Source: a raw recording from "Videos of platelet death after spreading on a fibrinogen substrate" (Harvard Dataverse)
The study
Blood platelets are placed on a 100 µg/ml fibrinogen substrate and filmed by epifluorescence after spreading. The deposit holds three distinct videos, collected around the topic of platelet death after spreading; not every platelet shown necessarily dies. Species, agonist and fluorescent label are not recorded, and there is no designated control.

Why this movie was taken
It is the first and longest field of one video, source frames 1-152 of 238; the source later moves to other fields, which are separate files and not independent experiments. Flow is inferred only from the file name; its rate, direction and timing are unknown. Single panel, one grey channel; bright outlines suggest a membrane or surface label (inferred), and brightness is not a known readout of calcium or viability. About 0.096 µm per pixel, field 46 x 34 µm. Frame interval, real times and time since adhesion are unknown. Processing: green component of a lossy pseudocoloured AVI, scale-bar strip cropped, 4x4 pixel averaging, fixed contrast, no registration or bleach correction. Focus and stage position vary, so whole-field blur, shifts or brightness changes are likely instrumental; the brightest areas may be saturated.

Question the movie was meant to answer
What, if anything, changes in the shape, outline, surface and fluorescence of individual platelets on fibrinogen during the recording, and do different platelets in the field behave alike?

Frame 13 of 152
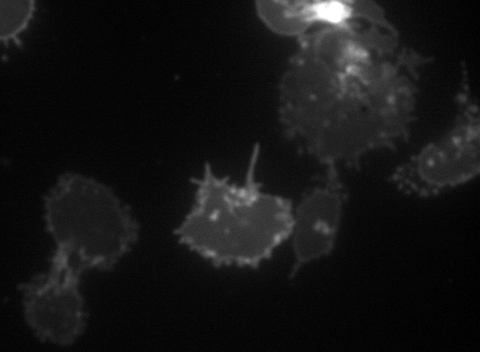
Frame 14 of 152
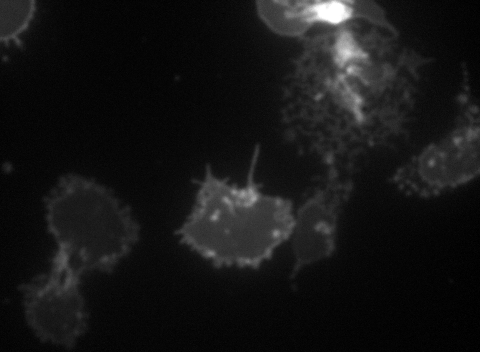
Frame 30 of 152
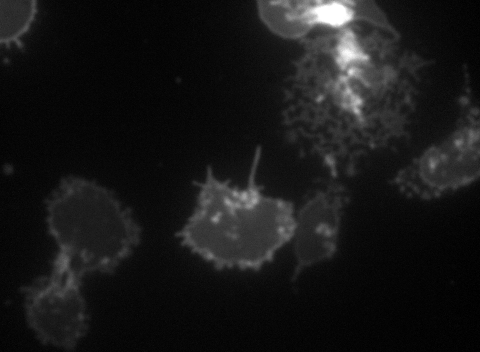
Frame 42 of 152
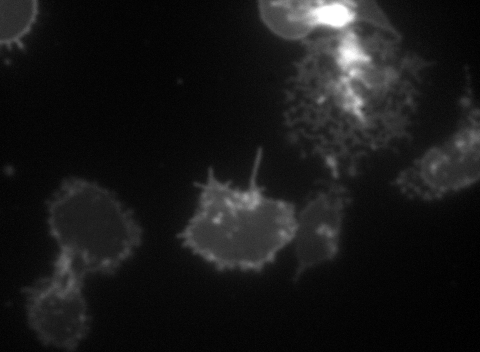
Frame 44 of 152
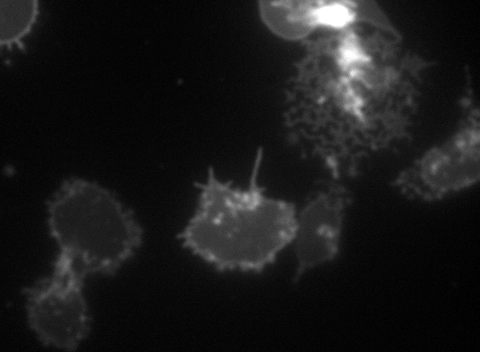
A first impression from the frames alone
An even platelet sheet becomes a labyrinth of cords and gaps within one frame step, then keeps that pattern on the same footprint. Seen: the dim sheet of frame 13 is a strand-and-gap mesh in frame 14, and label gathers into a ridge. The same cords can be followed to the end with little footprint shrinkage. Neighbours stay sharp, so this is not defocus. Known: integrin adhesions can outlast loss of cytoskeletal tension, and adhered membranes can rupture into pores. Inference: the adherent membrane may have perforated like a dewetting film, so that the winding pattern maps adhesion sites or cortical ties. Alternatively the mesh already existed in the lower membrane and was exposed when the upper membrane slid into the ridge. The fast failure with long-lived patterning is not the gradual blebbing or ballooning expected of a dying platelet.

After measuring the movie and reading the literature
Spread platelet turns into a fixed membrane mesh
In one platelet, a smooth, flat sheet was replaced between two consecutive frames by a mesh of strands and darker gaps that then stayed in place, but the recording probably skipped time at that point, so how fast it happened and what caused it are unknown.

One large platelet, spread thin on fibrinogen, is a nearly even sheet for the first thirteen frames. In frame 14 the same footprint holds winding cords and darker gaps, and a bright ridge has grown across its middle. The new pattern correlates with itself at 0.94-0.99 through frame 108, apart from one defocused frame, and at 0.85-0.89 near the end. The footprint shrinks 4% at the step and 7% by the end. Neighbours stay equally sharp, and the mesh survives a genuine refocus at 109-111, so focus does not explain it. Image averaging or compression could not confine such a pattern to one cell.

The first reader's stress on speed does not hold. Neighbours that keep their sheets also change more at this step than over twelve ordinary early steps, and a new spot appears at the left edge. It is the largest step outside blurred frames in two of three neighbours; the third changed more once before. Missing recorded time is likeliest; a disturbance of every cell is possible.

What happened to the membrane is inferred, because no label, viability marker or adhesion image exists. Places that become gaps lose about 30% of their signal above local background, cords keep theirs, and the ridge gains label. A rounded outline and the bridge to the platelet below are lost at or just after the step. This fits break-up of an adherent sheet, with some membrane drawn into a ridge. Several measurements pull the other way. Gaps never approach background and by frames 25-42 regain their former brightness. Mean sheet signal drops only 11%, to its frame-6 level. Simple unmasking of a lower membrane should have dimmed the sheet more, but unequal labelling could hide that.

A faint version of the later pattern precedes the event (r = 0.44, null maximum 0.24). It weakens towards the centre, mostly fails to clear the null in the right half, and is absent in the right-hand box. Existing attachments may have guided part of the mesh; an adhesion map is not shown, nor is a regular dewetting spacing.

The transition repeats in none of five other movies. Two later fields of the same file hold similar patchy end states, but they are not independent.

The record says only that platelets die after spreading. The nearest paper opened describes break-up of the spread procoagulant surface into vesicles on collagen. What remains new is a lasting mesh on fibrinogen, in one platelet. I score it as a well-seen single example of a known kind of break-up, with timing and cause unresolved.

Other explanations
1. Unmasking: a patterned lower membrane became visible when the upper membrane slid into the ridge. For: weak prior pattern match, ridge growth. Against: mean sheet signal fell only about 11%, not roughly half; cords did not dim; no prior match in the right-hand box. Unequal labelling or ridge haze could rescue it. About 25%; it shades into the favoured account.
2. Label rearrangement without perforation (clustering, internal membrane exposure, new label binding). For: gaps never approach background and brighten later; label unknown. Against: bridge loss and ridge growth. About 17%.
3. Focal-plane change revealing a basal pattern. Against: neighbour sharpness unchanged; mesh remains across the real refocus at 109-111. Under 3%.
4. Recording gap, edited frames or an unrecorded flow pulse: concerns speed and trigger, not whether the change happened. Missing time about 70%; a disturbance of all cells is the alternative, and the pixels cannot separate them.

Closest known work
Nearest: PMC6012506 (passages opened), platelets on collagen; its model legend says the expansive procoagulant surface "subsequently breaks up as a result of multiple coalescence events" to form PS-positive microvesicles. Same: break-up of a thin spread platelet surface. Differs: collagen, known labels, vesicles as the product. Left as new: a long-lived, stationary mesh on fibrinogen, in one platelet.
PMC5459805 (passages opened): ballooning and microvesiculation in aggregates on collagen; no mesh in the passages read.
PMC5102442 (passages opened): floral and fractal ruptures of the upper membrane in supported double lipid bilayers, nucleated at pinning sites. Same: a stacked adherent membrane opening in a branched pattern. Differs: pure lipid, not cells.
PMC6401164 (not opened; abstract): loss of cytoskeletal support at cell death leads to membrane rupture. General, not platelet.

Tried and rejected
Defocus (sharpness and blur matching): rejected. Rigid stage shift: rejected for the centre cell (0.05 px residual); the left cell keeps 0.6 px, so part of its jump may be displacement. Bleaching: rejected, brightness rises. Saturation: affects the ridge, not the sheet, so ridge gain is a lower bound. Regular dewetting wavelength: no clear periodic peak. Loss of one of two equal membranes: brightness drop too small.
Processing: 4x4 averaging, green-channel extraction and lossy compression could soften gap depth and alter fine texture, but cannot plausibly make a lasting pattern in one platelet while neighbours stay sheet-like. The files are single frames here, not a projection. Editing or excerpting before deposit could explain the abruptness.
Scan of other movies: flagged events, where inspected, were focus or exposure changes or a passing blur; not every flagged tile was viewed. A faint sheet appearing in scipping_field1 frames 75-90 looks like a focus change.

